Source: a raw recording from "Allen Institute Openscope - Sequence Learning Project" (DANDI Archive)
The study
Head-fixed mice on a running wheel passively watch three 2 s greyscale natural movie clips (A, B, C) during two-photon imaging of four visual cortical areas at two depths each. Random-order sessions precede and follow training on the fixed sequence A-B-C. The project asks whether cortical neurons come to predict a learned sequence, and whether this is common to several areas.

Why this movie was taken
One of many recordings, not chosen for its content; a random-order session with no earlier training on record. Awake male mouse 703100 (133 days, Cux2-CreERT2;Camk2a-tTA;Ai93), primary visual cortex, 275 µm deep, 42 min into the session. GCaMP6f in upper-layer excitatory neurons brightens when a cell fires. Left: fluorescence, fixed contrast. Right: dF/F against each pixel's median in this clip, 0% (black) to +85% (white), smoothed more; flickering speckle is noise. Pixels 1.2 µm; 142 frames, about 0.42 s apart, each averaging 4 raw frames, so fast timing is blurred. Motion-corrected by the authors. Stimuli, back to back, every 2 s from -1.2 s: C, C, grey, B, grey, A, A, A, A, grey, B, C, grey, B, C, A, grey, C, C, B, grey, C, A, C, B, grey, A, C, A, B, grey. Running: 3 s means 13-36 cm/s.

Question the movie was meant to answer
Which cells change brightness, when, and is there any relation to clips, grey screen or running?

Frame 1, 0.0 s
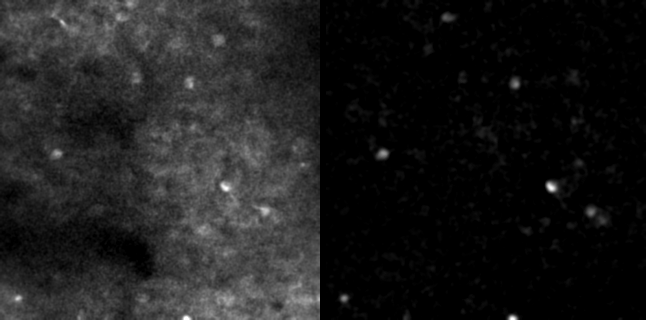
Excitatory neurons in the upper layers of mouse primary visual cortex are at work here, probably deep layer 2/3 pyramidal cells at this depth. Their somata sit in a mesh of labelled dendrites and axons that gives the diffuse glow, and the dark bands crossing it are probably shadows of blood vessels, where haemoglobin absorbs light and cells cannot be judged. Such cells receive visual drive through layer 4 and from neighbours, are held sparse by local inhibition, and can be boosted by locomotion. Spikes open calcium channels, and GCaMP6f reports the calcium, rising quickly but fading over hundreds of milliseconds, so brightness lags and outlasts firing.

The mouse has no recorded sequence training, so this minute tests ordinary clip selectivity, response reliability and running modulation rather than learned prediction.

About 1.2 s into a clip C that began before the movie, activity is sparse: roughly seven scattered somata stand above their own medians, two of them strongly, while most of the tissue stays near baseline. One of the moderately active cells shows a thin process, probably a dendrite, in raw fluorescence. Clip C may be driving these cells, but earlier input, running or spontaneous firing could equally explain them; only repeats can tell.

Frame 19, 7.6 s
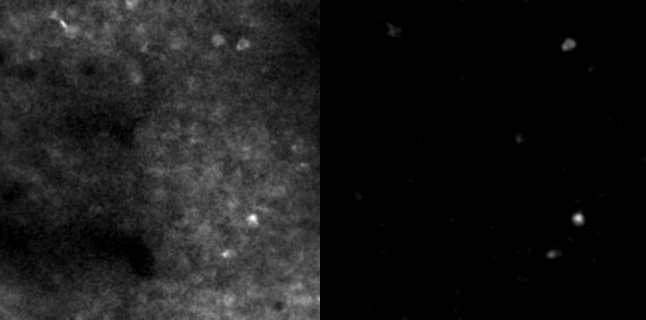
The active set turns over almost completely within seconds, as expected of sparse, selective layer 2/3 cells that spike briefly and whose calcium then decays. The strongest early cell dims by the end of the first C, then fires again, more strongly, 0.5 s into the second, and two others that were active in the first C are still bright too. All three have largely faded by 2.5 s, before that clip ends, while two close neighbours of the strongest cell light up. That would fit cells preferring different moments of C, though two showings cannot establish it.

Neuropil rises about 4% at 1.3 s, early in C, and again at 5.5-5.9 s, in mid-B. It sinks by the end of each clip and is lowest, about 5% below its median, in the following grey. That favours visual input shared by many dendrites and axons, although a slight focus shift could mimic part of it.

Firing does not require a clip: two somata are strongly active a second into the first grey. A soma with its process, and another at the top edge, light up abruptly at 4.2 s, still in grey, and only fade as B runs, so B did not start their firing. At 7.6 s, in the next grey, two neighbouring somata low in the right half and one in the upper right newly fire while the neuropil is at its lowest.

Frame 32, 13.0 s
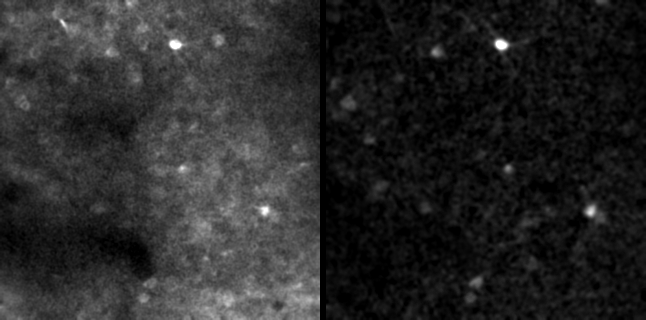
The population now passes from grey into three back-to-back A clips, giving the first hints of repeatable timing. Neuropil is low late in grey, rises at 0.4 s into the first A, falls later in it, and repeats this in the second. It is up again at 13.0 s, 0.2 s into the third. With the similar rise early in C, this favours shared drive at clip onset, though running is not ruled out.

One soma brightens about half a second into both completed A's, more strongly the second time, and dims by 1.3-1.4 s. Another, more central, is active late in both and strongest in the second. A left-edge cell fires strongly in mid-A in the second showing but only weakly in the first. These are candidates for different moments of A, with variable response size. 

A soma right of centre that lit up late in grey merely fades through the first A, probably residual calcium. At 13.0 s a soma with radiating dendrites is intensely bright, probably a burst that began around the end of the second A, since it was still dark at 12.6 s.

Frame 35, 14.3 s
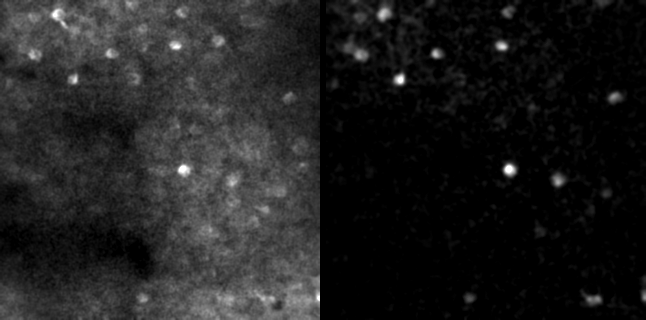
Layer 2/3 cells take turns during the third clip A (from 0.2 to 1.5 s in), as expected if each prefers particular features that appear at different moments. By 0.6 s, a central soma, one near the top, one at the left edge and one low in the field have brightened. All but the central cell then weaken within about a second, consistent with brief firing and calcium clearance. By 1.5 s, several other somata in the upper left and one right of centre have risen, one of them abruptly.

The central soma stays bright from 0.6 to 1.5 s, so it probably keeps firing. It is the earlier late-A candidate, and it responds sooner and more strongly this time. The near-top and left-edge cells also fired at about this moment of the second A, so three cells now share a repeatable order within the clip. The burst cell holds through 1.1 s, then clearly dims.

Neuropil again falls after the early part of A, even as more somata become active, so the two need not move together. Without a fine running trace, locomotion cannot be excluded. A fourth A, at 14.8 s, will test this order.

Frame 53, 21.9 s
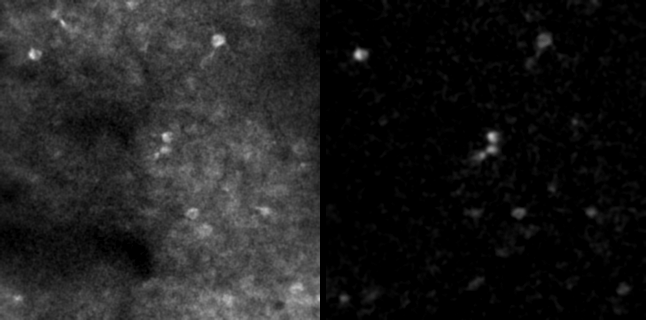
The fourth A largely repeats the third. The burst cell near the top fires again by 0.3 s in, and at 0.8 s the left-edge cell and, more weakly, the other near-top cell respond. The central soma climbs through the clip, stays bright until A ends and is near baseline 1.3 s into grey, fitting drive that stops with the clip followed by calcium clearance. A mid-left cell is strong here but was silent in mid-A before. Adaptation or a running change remains possible.

Grey again does not silence the layer. Two lower-right somata brighten 0.4-0.9 s into it, and they are the same two that fired in the grey at 7.6 s, which suggests drive by clip offset or by the blank screen.

B recruits few somata, chiefly a right-hand cell at 20.2 s, yet neuropil climbs through it to about 4.5% at 1.0-1.4 s and collapses by 1.8 s. In A the peak comes within half a second, so neuropil follows each clip's own time course and not onset alone; it peaked in mid-B the first time as well.

In C, a tight central group of two or three somata is already active at 0.2 s and strongest at 0.6 s. By 1.1 s an upper-right cell with its process joins in. An upper-left soma, bright as A ended, is bright again, so it is not selective for A alone.

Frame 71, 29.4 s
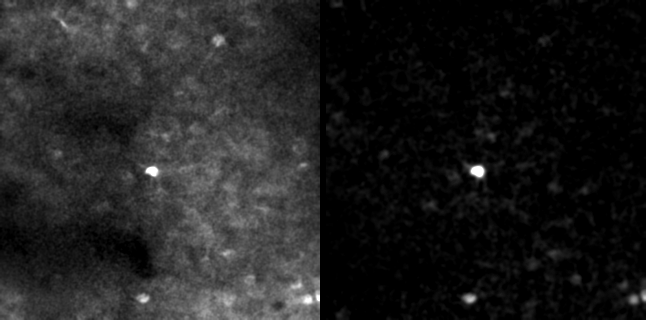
The layer 2/3 population leaves C for grey, then crosses B, C and A with a nearly new active set each time. Late in the first C, at 22.3 s, the upper-right cell bursts strongly enough to show several dendrites, a soma low in the centre fires intensely, and both then fade through grey.

Neuropil is low in grey, rises through B to about 5% at 1.3 s and falls again before or at its end, as in the two earlier B's. A course tied to B's content explains this repeat better than running, whose 3 s means change little here, although finer speed changes are unseen.

Grey still has strong firing: one of the lower-right cells of the previous greys is active from 0.7 s in, then fades in B as a neighbour rises. A soma right of centre lights up only as grey ends, as it did at 8.4-8.8 s.

The upper-right cell rises only modestly late in the next C, making it an unreliable late-C candidate. The central group's upper soma is intense 0.1-0.5 s into C, repeating its early-C firing of the previous showing; both of these C's followed B.

By 0.6 s into A, a soma left of the earlier A-responsive cell, already moderately active in C, is intensely bright, probably a burst. The earlier A cell itself stays dark, and the bottom-edge cells were already active in C.

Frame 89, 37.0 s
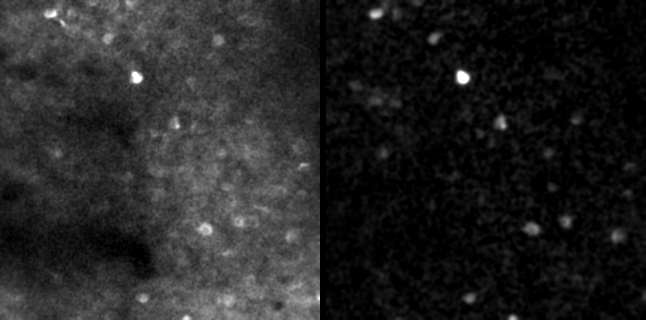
Layer 2/3 moves from sparse late-A and grey activity into two back-to-back C clips that recruit many more somata. The burst that began early in A has nearly decayed by 1.9 s; the central soma that fired through the earlier A's does not respond this time, so A drives it unreliably. In grey (1.1 s in) few cells are active and neuropil is low. It rises diffusely 0.4 s into C, again supporting visual drive.

A set of upper-left somata repeats late in both C's. One at the top edge is active 1.7 s into the first and strongly from 1.3 s into the second. Another brightens as the first ends, clears, then fires intensely from 1.3 s into the second. Others there brighten about 1.2-1.3 s into each. At 37.0 s, 0.2 s into B, the two late cells are still bright from C. Different cells peak earlier in both clips, at about 0.9-1.2 s, including one at mid-left and one near the upper-right corner, and that ordering fits cells tuned to different moments of C.

The upper-right cell that showed its dendrites late in an earlier C stays near baseline through both, so its late-C firing is unreliable. The cell near the corner is a different neuron.

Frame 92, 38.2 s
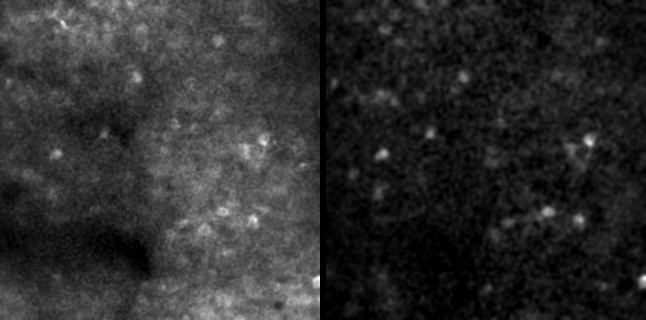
The layer 2/3 population drops its late-C activity and builds a new active set during B, from 0.2 to 1.4 s in. The intensely active upper-left soma dims at every step and is only modestly above baseline by 1.4 s, as expected of GCaMP6f clearing after a brief burst, so B apparently does not sustain it. The central and lower-right somata fall faster, within about 0.4 s.

By 1.0 s, a low central soma and one in the upper right light up, then largely fade. By 1.4 s, others replace them: a right-hand soma with adjoining weaker structures, probably dendrites or neighbours, and one at the right edge. The right-hand soma fired at about this moment in two of the three earlier B's, so it is the best mid-B candidate. The low central soma was silent in all three, so its firing is new here. A mid-left cell climbs gradually.

Neuropil is already raised at 0.2-0.6 s and climbs to nearly 7% by 1.4 s, its highest so far. Every earlier B also peaked in mid-clip, between about 0.7 and 1.4 s, whereas A peaks within half a second. B's later content is therefore the likeliest driver; brain state or running may set how large the rise is.

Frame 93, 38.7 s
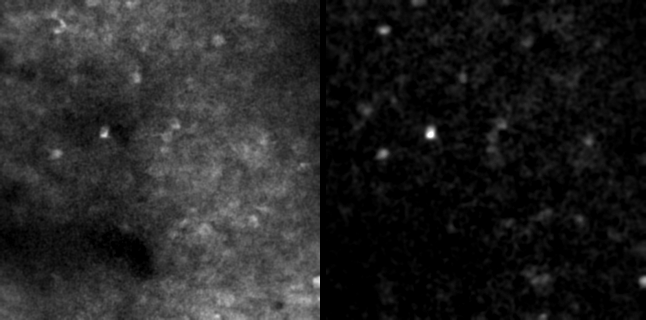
Layer 2/3 activity turns over again as B ends (1.9 s in), and most of the mid-clip responders stop firing. The right-hand soma and its adjoining structures, along with the two brightest somata low in the right half, drop toward baseline within about 0.4 s. That speed fits firing that had already stopped and fast GCaMP6f decay.

Meanwhile the small soma left of centre, moderately active at 1.4 s, becomes intensely bright, probably from a further burst, and a soma near the upper-left edge also strengthens. The small soma was silent at the end of all three earlier B's, so this firing may not be driven by the clip; the next B, at 46.8 s, can test it. The mid-left cell stops climbing and dims slightly, while the right-edge cell stays bright, so it probably fired for longer.

Neuropil falls from nearly 7% to 2% before grey begins, so losing the clip cannot explain this drop. It also fell by the end of each earlier B, which points to weaker shared drive from B's final part more than to a chance change in running or focus.

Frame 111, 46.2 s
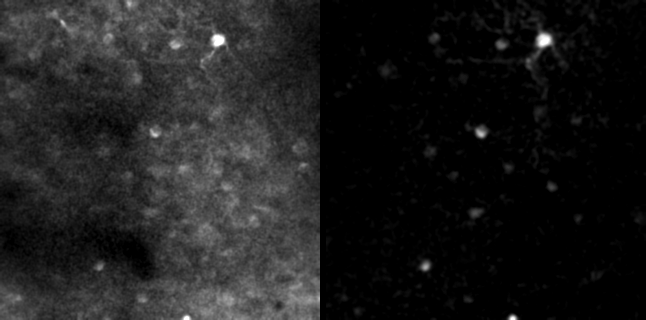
Layer 2/3 passes from late B through grey, C and A into another C, and firing switches among different cells. B's burst cell left of centre has nearly cleared 1.1 s into grey, while four neighbouring lower-right somata fire without a clip. Two of them also fired in the greys beginning at 6.8 and 16.8 s, and the one right of centre has now come on late in three greys, so blank-screen or clip-offset activity recurs in particular cells. One stays active early in C, so its firing is probably sustained or renewed.

By 1.7 s into C, several upper-left somata are intensely bright, including one at the top edge, supporting late-C drive there. At 46.2 s, 1.4 s into the next C, they are near baseline, although another early-C cell fired strongly at 45.4 s, so the failure is not a failure of the whole clip response.

Mid-A again activates cells near the top and at the left edge, and the central soma fires strongly by 1.3 s in, so the A order largely repeats. The burst cell near the top fires as A gives way to C, as it did after the second A.

At 46.2 s the upper-right cell fires strongly enough, probably in a burst, to reveal its branching dendrites, yet it was silent in the previous C: C-linked, but unreliable.

Neuropil is high late in the first C and low at 1.4 s into the second, as mean running drops from about 36 to 13 cm/s; state or running may scale a clip-locked response.

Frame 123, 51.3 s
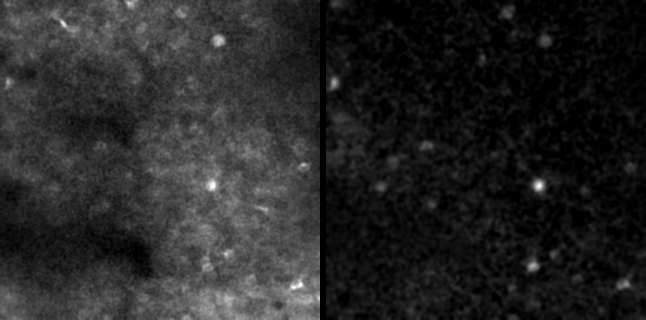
Layer 2/3 passes from C through B and grey into A, and this B tests the late-B candidates: neither the cell left of centre nor the upper-left edge soma is evident as B ends, so their earlier firing was unreliable or not driven by B. Mid-B holds up better. A low central soma is intensely active 1.1 s in, as in the last B at 1.0 s, although it was silent in the three before, and has faded as B ends. The right-hand soma fires again at 1.5 s, as in most earlier B's.

The upper-right cell dims early in B, then brightens again as B ends, so it fires anew; its activity is not confined to C.

Neuropil peaks in mid-B, as in every B so far and now at slower running, stays raised to its end, sinks to about -5% in grey and is higher 0.5 s into A. That favours visual drive over running.

One lower-right soma fires 0.4-0.8 s into grey and then decays. It has now done so in five of seven greys, the clearest grey-linked cell. In A, left-edge and, weakly, near-top somata are active, fitting earlier A's. The brightest soma, right of centre, was already rising as grey ended, as it has in several greys, so A did not start its firing.

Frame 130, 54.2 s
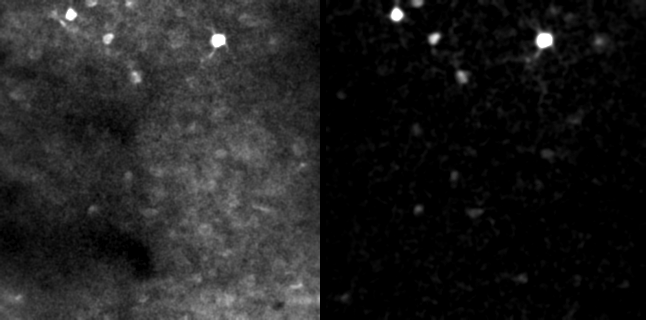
Layer 2/3 moves from mid-A into C, and late C brings back several strongly active upper-left somata. At 1.4 s in, one flares abruptly from near baseline, probably in a burst, as two neighbours strengthen. Because the previous C at this same phase found this region near silent, responses there are variable. Running is slow now too, so slowing alone does not explain that gap.

The upper-right cell brightens by 1.3 s into A and is already intense 0.2 s into C, so C did not start its firing. Its dendrites are clearest 0.6 s into C, then dim, so firing has probably eased; the soma is brighter than the display can show and would hide its own decline.

The soma right of centre decays steadily through A, as expected after firing that began in grey. The central A cell does not respond. At the left edge, activity passes between neighbours: one fades late in A as another rises, peaking 0.6 s into C.

Neuropil is lowest late in A, rises at 0.2-0.6 s into C and falls by 1.0 s, the early peak it usually shows in C, again favouring visual drive, although finer running changes remain unseen.

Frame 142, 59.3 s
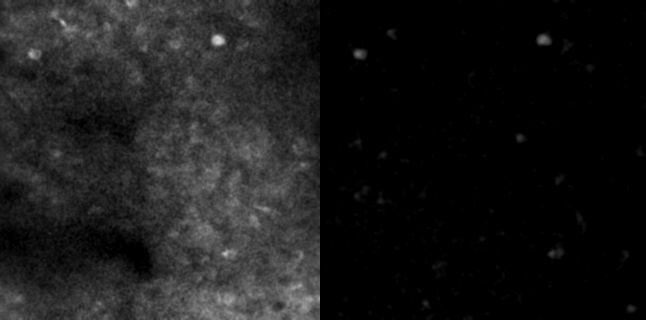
Layer 2/3 passes from late C through A and B into grey, with activity first turning over and then thinning. The upper-left C cells clear early in A; the one that is bright 0.3 s in had fired from late C. The usual A cells, central, near the top and at the left edge, all stay quiet, so A drive to them is not guaranteed. The left-edge soma that peaks at 1.1 s is a close neighbour that was also active in C and stays bright into B. A group right of centre is active too. By 1.9 s the burst cell near the top is intensely bright, as around the end of several earlier A's, and it only decays through B.

B recruits only weak cells, and the low central mid-B responder does not fire.

The upper-right cell dims gradually across A, B and grey. Its dendrites are lost by about 0.7 s into A, while its soma is still too bright for the display to show a decline. Its edge then fades about twice as slowly as after its 22 s burst, so tapering firing is likelier than one past burst.

Neuropil is higher 0.3-1.1 s into A, dips at B's onset, peaks weakly in mid-B and is low 0.5 s into grey, keeping its clip-locked course at reduced size. Even so, an upper-left soma newly lights up in grey, and the recurrent lower-right grey cell begins to rise.

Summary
Upper-layer excitatory neurons in visual cortex combine visual drive with recurrent and state-dependent input while inhibition keeps firing sparse. GCaMP6f reports spike-driven calcium, so a burst outlasts its spikes. Throughout the minute a few somata were bright at a time, and most of the set changed within a second or two. The changes were not random. In A, near-top and left-edge somata fired at about 0.5-0.9 s, then a central soma later, in most showings. In C, one cell right of centre fired at about 0.5-0.9 s, and upper-left somata from about 1.1 s to the end, clearest in the C's beginning at 32.8, 34.8, 40.8 and 52.8 s. In B, few somata responded, mainly a right-hand cell at about 1.5 s. Neuropil rose within half a second of A, early in C, but only in mid-B (0.7-1.5 s), and sank in grey. Responses failed often: the upper-left cells largely in the C at 44.8 s, and all three A cells in the last A. Some cells fired in grey, and one did so in five of seven full grey periods.

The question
The movie answers most of this. Which cells brighten, and when, is clear, and so is a relation to clips and grey. Among 73 of the brightest sites, 28 followed stimulus and time within it better than shuffled labels (p<0.01; under one expected by chance). The pattern across sites, compared with the other repeats, identified 23 of 29 stimuli, against about 7 by chance and 17 in the best of 200 shuffles. Clip and time explained about three quarters of the neuropil variance. Individual cells are selective but unreliable; the late-B candidates failed their repeat, and the bright bottom-edge soma at 46.2 s had been active since the preceding A. Grey lowers neuropil by about 4% without silencing somata. Running is not needed for this neuropil pattern: its early A peak and mid-B peak also appear, more weakly, in another mouse that stood still. Here 3 s speed barely predicted neuropil once clip timing was removed (r about 0.2, 20 bins), so a small effect on response size, or fast speed effects, remain open. Nothing here tests learned prediction.

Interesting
1. Neuropil and somata separate: neuropil has a reliable time course for each clip while its somata come and go, and it fell late in the third A as more somata lit up (14.3 s). In mouse V1, neuropil responses to gratings are more reliable than those of neighbouring somata [PMC5519560]. It may report shared incoming axons and dendrites more than local output. I am fairly confident of the pattern, less of the source. Imaging labelled axons separately, with a static reference label, would test it.

2. One lower-right soma fires 0.4-0.9 s into five of seven full greys and rises again in the last, and a soma right of centre often comes on as grey ends. The first may respond to clip offset or be released from suppression by the clips. I am fairly sure of the recurrence (p about 0.002 by shuffling), unsure of the cause. Greys of varied length, with running and pupil traces, would separate these.

3. A central soma fires strongly early in C only in the two C's that follow B (21.4 and 26.9 s), not in six others. Clip order may matter before any training, but two cases found after the fact could be chance. Many repeats of every clip pair would settle it. The upper-right cell's dendrites, by contrast, cannot be shown to fade before its soma, because the soma exceeds the display range from about 52 to 56 s.

